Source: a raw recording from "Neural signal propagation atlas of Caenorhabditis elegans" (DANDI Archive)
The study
The authors stimulate single head neurons of immobilized, awake C. elegans one at a time with a cell-sized two-photon spot, usually about every 30 s, while imaging calcium across the head, to measure how activity passes between neurons and compare it with the anatomical wiring.

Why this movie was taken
It is one of many recordings made for the atlas, not chosen for what it shows. It is an L4 larva, worm 86, wild-type background (AML462), with nuclear GCaMP6s (brighter = more calcium) and the light-activated actuator GUR-3/PRDX-2 throughout its neurons. Left: fluorescence; small spots are neuronal nuclei, much larger blobs probably are not neurons. Right: dF/F against the first 7 s, orange up, blue down, saturating at +/-60%, each frame averaged with the one before; movement gives paired orange and blue edges. Each frame is a maximum projection of about 25 spinning-disk planes, so depth is lost. 2 volumes/s, 0 to 58.99 s, 119 frames; no motion or bleaching correction; scale not recorded; the view may be rotated or mirrored. One pulse, 7.5 to 8.0 s, is aimed at an unidentified neuron. A drawn ring (41% from left, 46% from top of each panel) marks the aim from 3 s before the pulse, red during it. A flash only during the pulse can be laser artefact.

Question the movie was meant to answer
Does calcium change in the targeted neuron or in other head neurons around the pulse, and if so where, when and in which direction?

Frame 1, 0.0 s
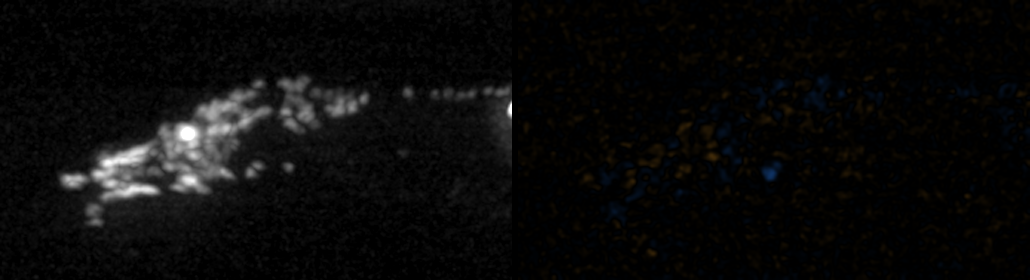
The head nervous system of this immobilized, awake L4 worm is resting before stimulation, with only weak ongoing calcium fluctuations. Its neurons pack into ganglia around the nerve ring, where they exchange signals through chemical synapses, gap junctions and extrasynaptic neuropeptides. Most C. elegans neurons are known to use graded potentials; depolarization opens calcium channels, and nuclear GCaMP6s reports the resulting rise with some delay. Dense nuclei taper toward the probable nose at left, while a single file running backward from a posterior cluster looks like ventral cord motor neurons behind the retrovesicular ganglion, so ventral is probably up. The large bright body at the right edge probably is not a neuron.

The pulse at 7.5 s should depolarize one neuron in the crowded ganglia through GUR-3/PRDX-2, testing whether its activity excites or inhibits others.

For now, nuclei scatter slightly above and below their 7 s mean, with no coordinated activation. The clearest departure is a nucleus among the few set apart behind the ganglia, away from the cord, which sits below its mean and so should be higher at some point before the pulse. One very bright nucleus in the ganglia is near its own mean; its brightness could reflect high expression as much as high calcium.

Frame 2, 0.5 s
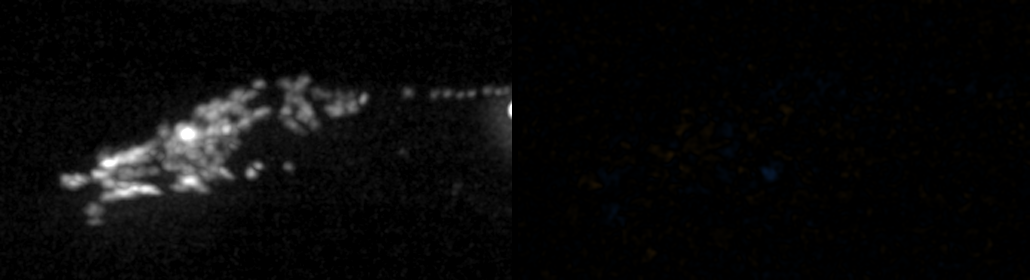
The head neurons stay at rest, with no nucleus or group switching on in this half second. The weak departures from the mean fade nearly everywhere at once. Because this frame is averaged with the one before while the first had no predecessor, much of that fading is probably noise cancelling rather than neurons settling together.

The nucleus set apart behind the ganglia is the exception worth following. It jumps in the fluorescence from about a third below its mean to near it, so the dip still shown is mostly carried over by averaging with the first volume. A step that large in half a second is quick for a slow spontaneous calcium rise, although C. elegans neurons are known to drift in activity without any stimulus; a slight shift in depth would do the same, and two volumes cannot separate them. If it is a real rise, it precedes the pulse by seven seconds, so later changes in this cell could not automatically be credited to the stimulated neuron.

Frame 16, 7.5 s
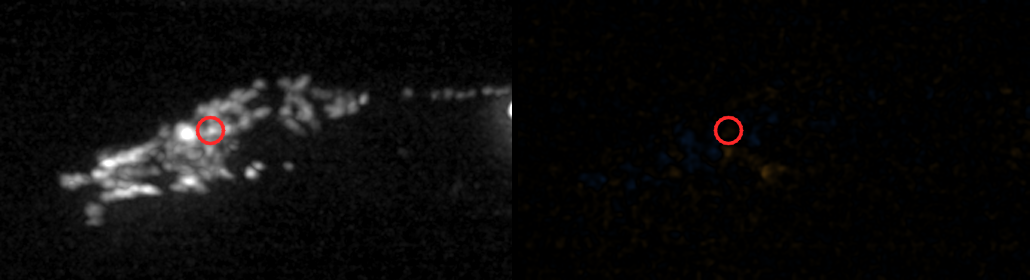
The pulse has just begun, and the targeted neuron, just behind the very bright nucleus in the crowded ganglia, has not visibly responded. The faint rise inside the ring is no larger than the earlier flicker. That is not yet a failure: GUR-3/PRDX-2 must first depolarize the cell, calcium must then reach the nucleus and bind slow GCaMP6s, and this frame is averaged with one from before the pulse. No laser flash has appeared yet either.

The nucleus set apart behind the ganglia was still below its mean at 3 s, near it at 4 s and above it by 5 s, where it has stayed, though unevenly. This supports a modest spontaneous rise that began before the pulse, so its present level cannot be credited to stimulation.

The slight dip ahead of the target includes the rear flank of the very bright nucleus, which has slid by roughly a tenth since the start. Because that fall came before the light, evoked inhibition cannot have begun it. Weak rises among cells behind the target are too patchy to separate from a small tissue shift.

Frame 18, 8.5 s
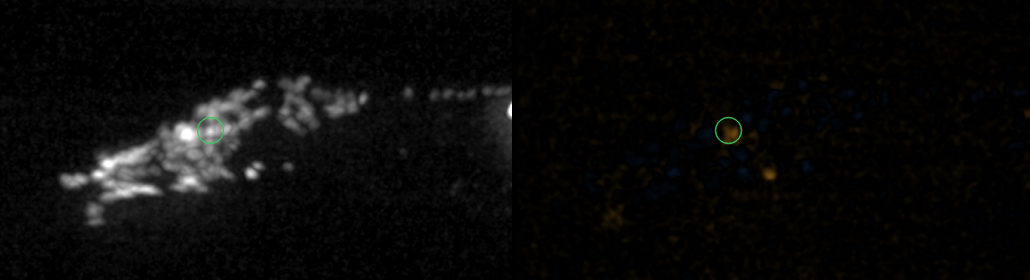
The targeted neuron cannot yet be credited with a calcium response. Its nucleus brightened sharply at 8.0 s, by over 40% and still within the pulse, but by 8.5 s the raw fluorescence has fallen back close to its 7.5 s level. The rise still inside the ring is at least partly carried over by averaging with the 8.0 s volume. GCaMP6s is known to decay over seconds, so so brief a jump fits laser-excited fluorescence better than calcium entry. The flash is still informative: it centres on the nucleus in the middle and rear of the ring, showing which cell the light reached. A small real rise may lie underneath; the next volume, free of the pulse, should show it.

The nucleus set apart behind the ganglia now stands out more compactly and slightly more strongly. This extends its pre-pulse climb, so it is probably still spontaneous, although added drive from the target cannot be excluded.

The dip ahead of the target looks more broken up, but the rear flank of the very bright nucleus remains about a tenth below its starting level, much as before the pulse. It therefore shows no step that would suggest evoked inhibition. No other neurons respond clearly.

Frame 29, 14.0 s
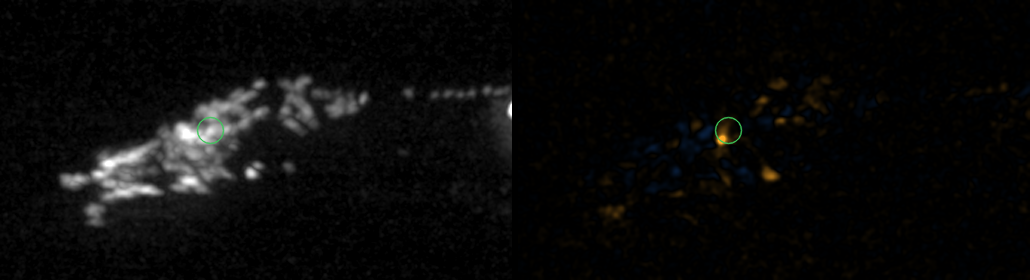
A neuron at the edge of the target spot has now switched on, and this is the first convincing calcium rise since the pulse. The brightening at the ring's centre collapsed within one volume and left only a weak signal at 9.5-10.0 s, supporting laser-excited fluorescence as the source of the 8.0 s jump. A compact nucleus on the ring's nose-facing, probably dorsal, edge then rose by about 30% at 10.5 s, reached about 80% at 12.0 s, and is as high at 14.0 s.

This nucleus lies about one nuclear diameter from the centre of the flash, so it may be a neighbour driven by the targeted cell, or one partly hit by the light. It could also be the target itself if the flash and the nucleus lie at different depths. The delay of about 3 s does not decide: in other recordings of this dataset, aimed-at neurons also rise one to several seconds after their flash. One trial cannot exclude spontaneous activity.

The set-apart nucleus remains elevated but dips at 13.0 s and recovers, so it shows no clear step tied to the pulse. At 14.0 s, scattered rises toward the posterior cluster appear alongside dips farther forward. Their sudden, mixed pattern looks more like a small tissue shift than spreading excitation and inhibition.

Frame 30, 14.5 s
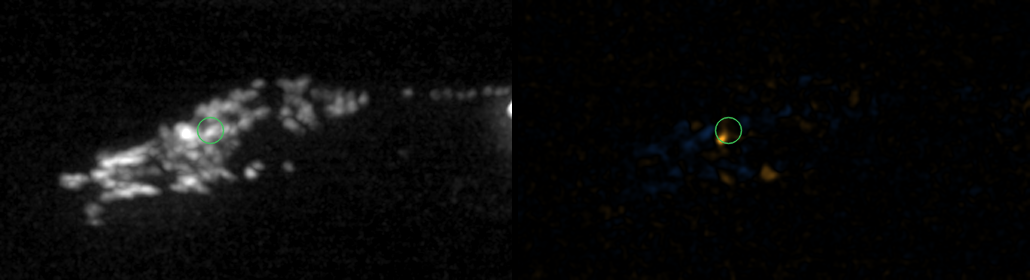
The neuron at the edge of the target spot keeps a clear calcium rise while the scattered changes around it collapse. It has now stayed high for more than two seconds, in the same place, through a disturbance that altered much of the head. That supports sustained calcium entry, probably prolonged depolarization stretched further by slow GCaMP6s. In this volume alone its rise drops from about 85% to about 46%, but the whole head dims by about 5% at the same moment, so a shift in depth probably accounts for much of the loss and it should not be called recovery.

The rises toward the posterior cluster have almost all gone within one volume, some giving way to faint dips. GCaMP6s is known to decay too slowly for that, so this strengthens the tissue-shift reading and gives no evidence that excitation spread there.

The set-apart nucleus remains elevated but lower, continuing its uneven, pre-pulse fluctuation. A small nucleus on the probable dorsal side of the ganglia stays faintly raised, and weak dips persist nearer the nose and on the flank of the very bright nucleus. Neither is yet strong enough to count as a response.

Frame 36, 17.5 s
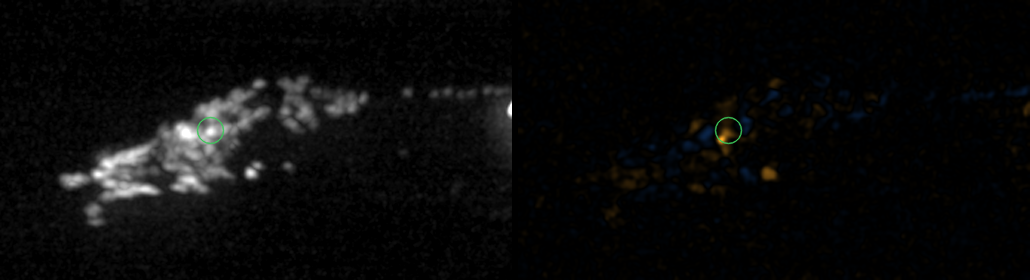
The neuron at the edge of the target spot keeps its calcium high, about 60% above its start and more than five seconds after its strong rise at 12.0 s. Holding this long probably means continued calcium entry, since GCaMP6s decay alone should have lowered the signal. The nucleus at the centre of the ring, where the flash was, is now brighter too, by about 25%. It is growing while the edge nucleus is not, so it is probably more than spilled light: the targeted cell may be responding weakly and slowly beside a stronger neighbour, or a single cell may be shifting under the ring.

The set-apart nucleus sank to a low at about 14.5-15.0 s, then climbed from 16.0 s to its strongest averaged level at 16.5-17.5 s. Delayed drive from the target is possible, but this cell was already rising and falling before the pulse, so a spontaneous fluctuation remains simpler.

The mixed rises and dips from nose to ventral cord at 17.5 s appear abruptly, many of them paired, which fits tissue movement better than spreading activity. The dip on the flank of the very bright nucleus continues a fall that began before the pulse, so it is not clear inhibition.

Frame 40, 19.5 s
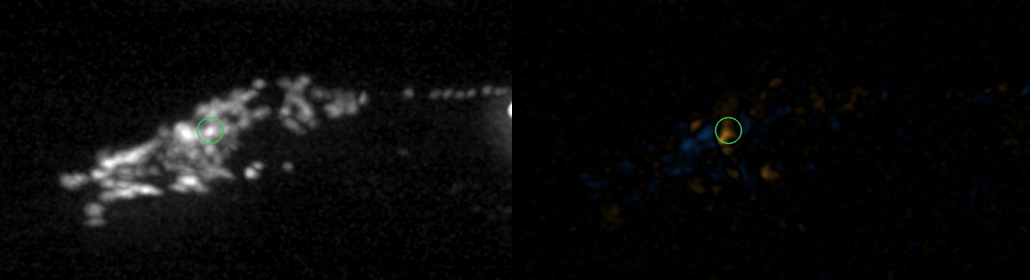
The neurons at the target spot still hold raised calcium, about seven and a half seconds after the strong rise, but they no longer move together. The edge nucleus eases from about 60% to about 45% above its start, while the nucleus at the centre of the ring stays roughly 25-30% up, so the rise now lies mostly inside the ring. Two neighbouring cells with different time courses would do this, the central one perhaps the targeted cell, held depolarized by lingering GUR-3/PRDX-2 signalling or its own slow conductances. A shift of one cell remains possible.

The set-apart nucleus looks weaker and less compact at 19.0-19.5 s. A swing of this size lies within the rapid flicker it shares with distant nuclei, so movement in depth explains it more simply than a spontaneous downswing, and it says little about whether the cell follows the target.

The very bright nucleus and dimmer cells on its flank, just noseward of the target, are now more broadly below their starting level. This extends a smooth fall that began before the pulse rather than a new step, so a spontaneous calcium decline is likelier than evoked inhibition, though a change of depth cannot be excluded. The ventral cord dips vanished by 18.0 s, as expected of movement.

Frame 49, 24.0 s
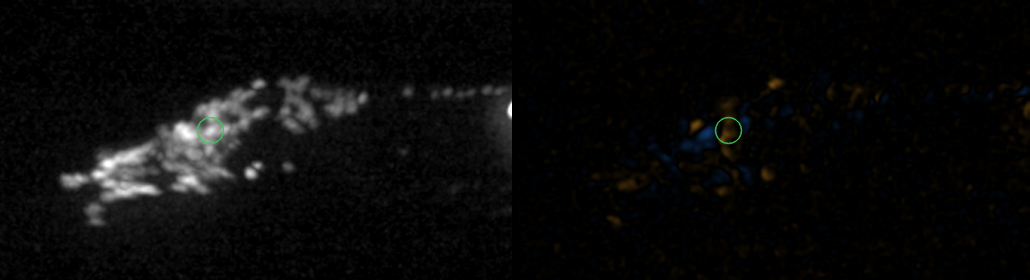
The neurons at the target spot are starting to recover. The edge nucleus, about 60% above its start at 16-18 s, slides to roughly 30-45% by 22.0-24.0 s, and the central nucleus fades from about its 20-21 s peak as well. A gradual fade over several seconds fits waning depolarization, with calcium clearance blurred by slow GCaMP6s, although drift in depth could add to it.

The set-apart nucleus rebounds at 20.0 s and swings up and down to 24.0 s around a still raised level. Swings this abrupt are probably movement, so they are weak evidence of independence from the target.

The very bright nucleus itself is dimming: its clipped core begins to fall visibly and its rear flank is about a quarter below its start. The compact rise on its noseward-ventral side has been level since about 18 s, so the two do not change in step as a simple displacement would require. A calcium decline is more likely, but began too early to be evoked.

A nucleus at the probable ventral rear edge of the ganglia has brightened gradually, to about 35-40% by 22-24 s. A dim nucleus in the posterior cluster also begins to rise, by roughly a quarter. Starting so slowly, either could be spontaneous, slowly driven or shifted tissue.

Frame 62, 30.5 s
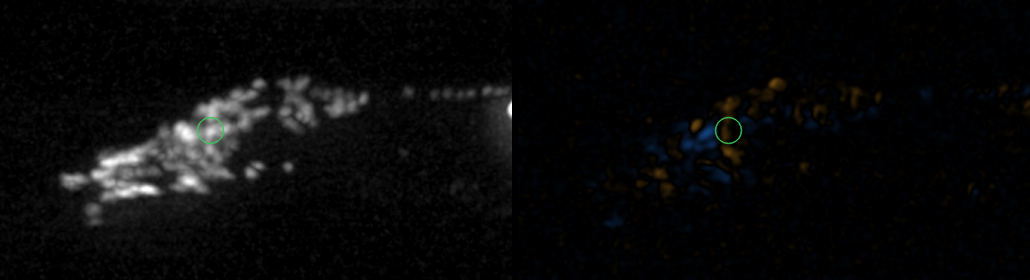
The neuron at the edge of the target spot has largely recovered. Its compact signal weakened through 25.0-27.0 s and is now about 15-20% above its start, with a similar faint residue at the ring's centre. This slow decline probably reflects ending depolarization, with calcium clearance and GCaMP6s unbinding trailing behind. Patches above and below the ring flare at 30.5 s amid wider mixed changes, so they look more like tissue shift than activity passing to neighbours.

The set-apart nucleus weakened unevenly, with a partial return at 26.5-27.0 s, and is near its baseline from about 28 s. It declined in roughly the same window as the target, but its pre-pulse start still favours a spontaneous fluctuation.

Two other nuclei are brightening. The posterior-cluster nucleus, at its starting level until about 18 s, has climbed steadily to about 50% above it, while its immediate neighbours stay nearly constant; a slow, probably spontaneous calcium rise is likely. The ventral rear-edge nucleus stays raised by about 45% without a clear paired dip, and its late, gradual onset gives no firm link to the pulse.

The very bright nucleus keeps dimming smoothly, by about a quarter on its rear flank, while the rise beside it stays level. That argues against displacement as the main cause and leaves falling calcium likelier.

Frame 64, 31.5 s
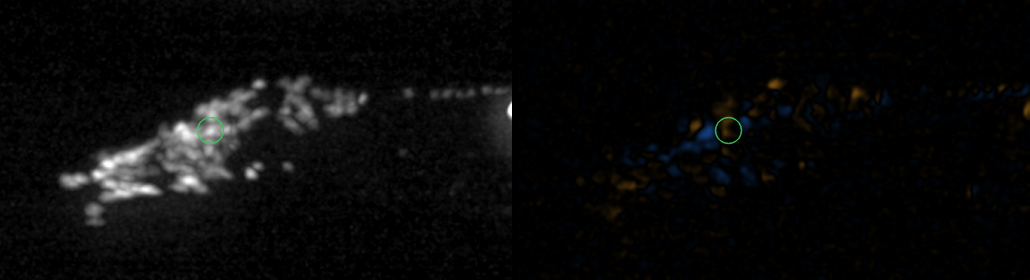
The neuron at the target spot stays near the end of its recovery. The nucleus under the ring looks slightly brighter at 31.0 s and dimmer again at 31.5 s, leaving only a weak rise on the nose-facing side, so its calcium has probably almost returned to rest rather than started a second response.

The flare below the target has nearly vanished within a second and the one above has faded. Near the nose, a pair of nuclei flips from below to slightly above its mean, while the ventral cord neurons take on alternating rises and dips. These reversals support tissue movement, not signal spread.

The set-apart nucleus flickers around its baseline. The ventral rear-edge nucleus stays raised. The posterior-cluster nucleus is now about 60% above its start, continuing a climb that began some 12 seconds after the pulse; its neighbours have not moved or brightened in step, so a real, probably spontaneous calcium rise is likely. The very bright nucleus continues its slow fall.

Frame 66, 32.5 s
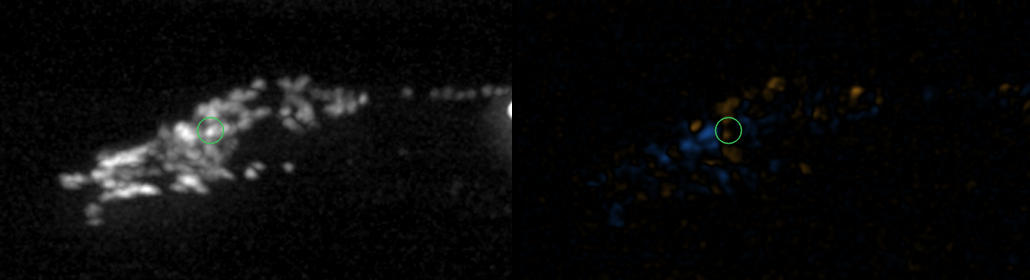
The head network shows no new wave of activity, and the neuron at the target spot adds no second response. Its compact nucleus still shows in the fluorescence, but only a thin residue remains inside the ring, as expected near the end of recovery.

The patches above and below the target have returned after fading at 31.5 s. Coming and going this fast fits tissue movement better than delayed signalling to neighbours. The pair near the nose also dims within half a second and falls below its mean, undoing its last flip, while the ventral cord's alternating pattern fades. GCaMP6s unbinds too slowly for such reversals, so focus or position is the likelier cause.

The dip over the very bright nucleus now extends noseward as a band of dimmer cells. Its core and flanks have faded smoothly for most of the recording while the rise beside it stays level and most other nuclei hold their brightness. Falling calcium therefore explains it better than displacement or uniform bleaching, and its pre-pulse start argues against evoked inhibition.

The posterior-cluster nucleus keeps climbing and the ventral rear-edge nucleus stays raised, the latter less compactly. The set-apart nucleus is back near its baseline.

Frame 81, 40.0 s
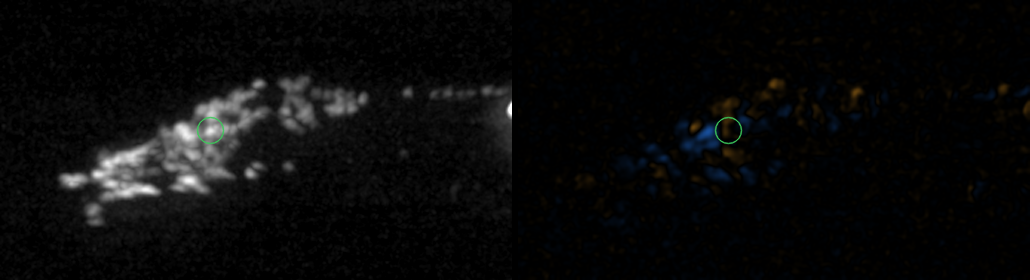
The head network stays quiet through this interval, and the neuron at the target spot remains close to recovered. Its nucleus still stands out in the fluorescence, but only a faint residue is left in the ring, neither growing nor clearly ending. That could be residual calcium, or a small displacement since the 7 s reference.

The very bright nucleus stops falling at about 35 s and then holds, its core at least a fifth and its rear flank about a third below the start. A decline that levels off fits calcium settling at a lower value better than continued bleaching, though depth could contribute.

The set-apart nucleus flickers slightly above its mean until about 36.5 s and is near its baseline at 40.0 s, its spontaneous upswing over. Its cord-facing neighbour has eased to about 15-20% below its start.

The ventral rear-edge nucleus stays roughly 40% up. That fits a lasting tonic depolarization, but a fixed shift would also persist, and a faint dip now lies beside it. The posterior-cluster nucleus pauses in its climb, holding around 55-65% above its start, with little change in its neighbours. The pair near the nose keeps flickering, and the ventral cord shows adjacent rises and dips, as movement would produce.

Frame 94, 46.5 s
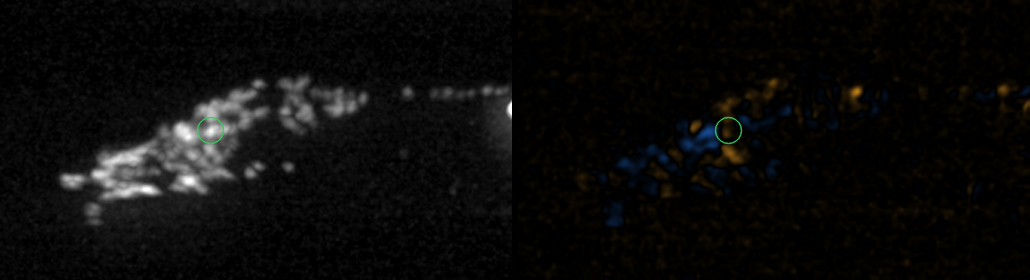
The head network shows no coordinated activity, but one neuron in the posterior cluster resumes its rise in calcium. Its compact nuclear signal, already about 80% above its start at 42-43 s, passes 100% from about 44 s and holds at 46.5 s. The climb as a whole began at about 20 s, some 12 seconds after the pulse, and has been slow and stepwise, so it is probably spontaneous; slow drive from the target cannot be excluded. Faint alternating rises and dips among its neighbours mean movement contributes to the short swings.

The ventral rear-edge nucleus swings up and down, then drops sharply between 45.5 and 46.5 s. That is abrupt for GCaMP6s and matches the flicker it shares with distant nuclei, so the swings are probably changes of depth. They leave open whether its longer, steadier elevation is calcium.

The neuron at the target spot keeps only its faint residue, with no second response. The patch beside it, away from the cord, strengthens and fades quickly, again favouring movement over delayed signalling. A bright nucleus just behind the nose has begun to dim, by roughly 15-20%, as nuclei at the nose end brighten slightly. The very bright nucleus stays at its lower level, while the set-apart nucleus stays near baseline.

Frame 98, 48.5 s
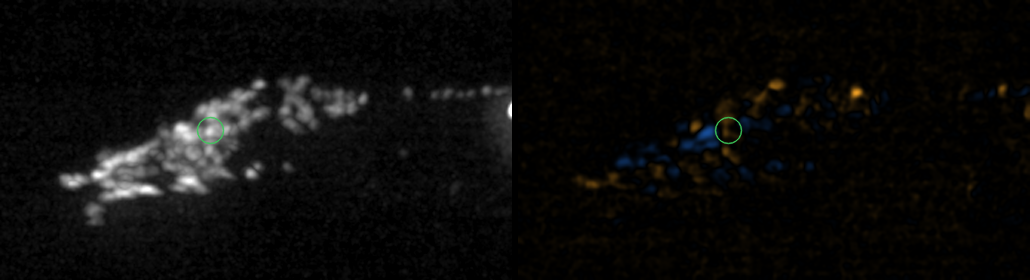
The posterior-cluster neuron is the best candidate for ongoing activity. It holds a compact rise, now about 115% above its start, in every volume from 46.5 to 48.5 s while other cells around the head reverse, which favours sustained calcium entry over passing movement. Its climb has been under way since about 20 s and has no clear tie to the pulse, so it is probably spontaneous; a slow focus shift is less likely because its neighbours change little.

The pair near the nose stays below its mean to 47.5 s, then returns almost to it by 48.5 s, as nuclei at the nose end become faintly raised. At the same time the patch beside the target, away from the cord, shrinks, and alternating rises and dips reappear along the ventral cord. Such widely spaced changes within about a second look like one tissue shift. The ventral rear-edge nucleus regains a compact rise in that same shift, so movement explains much of its swinging.

The target neuron keeps only its faint residue and the set-apart nucleus stays near baseline or slightly below. The very bright nucleus holds at its lower level, and the bright nucleus just behind the nose is now about a fifth below its start.

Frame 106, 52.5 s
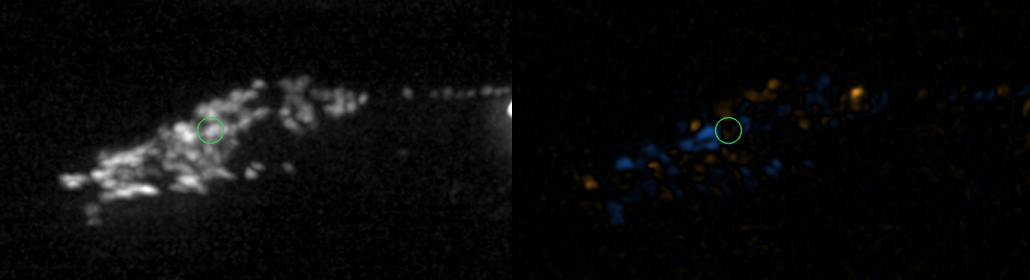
The neuron at the target spot shows no second response. Its faint residue persists to 52.0 s, then almost disappears at 52.5 s. This could complete its recovery, but all nuclei together dim by about 9% in that one volume: the patch beside the target nearly vanishes, the ventral rear-edge nucleus weakens, and the pair near the nose falls well below its mean and looks dimmer in the fluorescence. Calcium unbinds from GCaMP6s too slowly for such an abrupt joint fall, so a small shift in position or focus is likelier than shared inhibition.

The posterior-cluster neuron stays compactly raised throughout, including across that shift. Some thirty seconds of rise and elevation strengthen the case for sustained, probably spontaneous calcium entry, though a fixed displacement in depth remains possible.

The set-apart nucleus stays near or slightly below baseline, so its earlier upswing has not returned. The very bright nucleus and the rise beside it hardly change, as they have since about 35 s. The bright nucleus just behind the nose, by contrast, has kept fading and is now about 30% below its start; it could be losing calcium or slowly moving out of focus.

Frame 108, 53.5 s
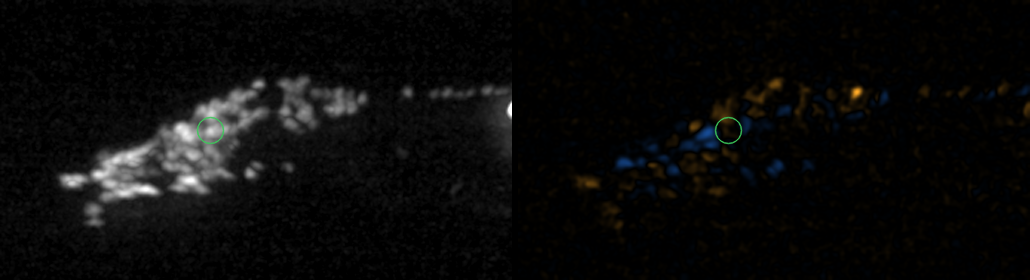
The head tissue probably shifts back after the disturbance at 52.5 s, with no new wave of neural activity. The pair near the nose brightens in the fluorescence by 53.0 s and goes from well below its mean to slightly above it by 53.5 s. Over the same second, weak rises return among ganglion cells and along the ventral cord. So quick and widespread a reversal argues against the pair having been inhibited at 52.5 s.

The neuron at the target spot looks more compact at 53.0 s, but its ring holds only a trace of dF/F, so this is probably sharper focus rather than a second response. The patch on its cord-facing side strengthens during the same shift and cannot be credited to signalling.

The posterior-cluster neuron keeps its compact rise through this reversal too, still consistent with spontaneous calcium entry. Among the set-apart nuclei, the compact dip belongs to the cord-facing neighbour of the one that rose earlier. That neighbour has been sinking slowly and now lies 20-30% below its start, from falling calcium or depth; the nucleus that rose earlier is only slightly below its mean.

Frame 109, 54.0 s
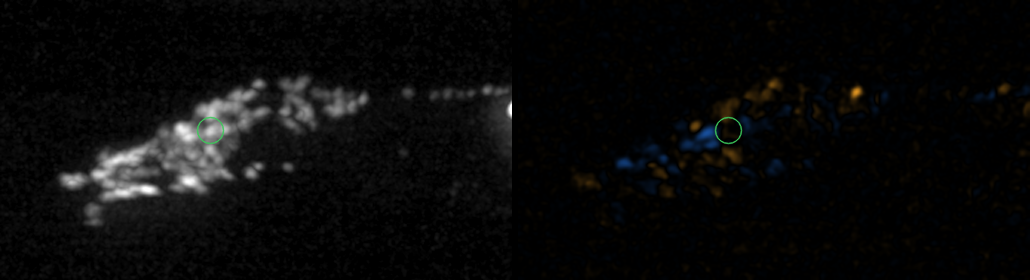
The head tissue appears to shift again, with no coordinated neural response. The pair near the nose dims and falls from slightly above its mean to slightly below it within half a second, undoing its last recovery. Several nuclei in the middle of the ganglia also lose their sharp outlines in the fluorescence, while one just outside the target spot, away from the cord, becomes clearer and its dF/F patch returns. Such opposite changes in neighbouring cells fit a change in depth or position better than excitation and inhibition spreading from the target 46 seconds after the pulse.

The neuron at the target spot shows no second response: its nucleus looks slightly more diffuse and the ring holds only a trace of signal. The posterior-cluster neuron stays compactly raised through another shift, still consistent with sustained, probably spontaneous calcium entry. The compact dip on the cord-facing member of the set-apart pair weakens in this volume, so part of it is movement, although its slower decline remains. The very bright nucleus stays at its lower level.

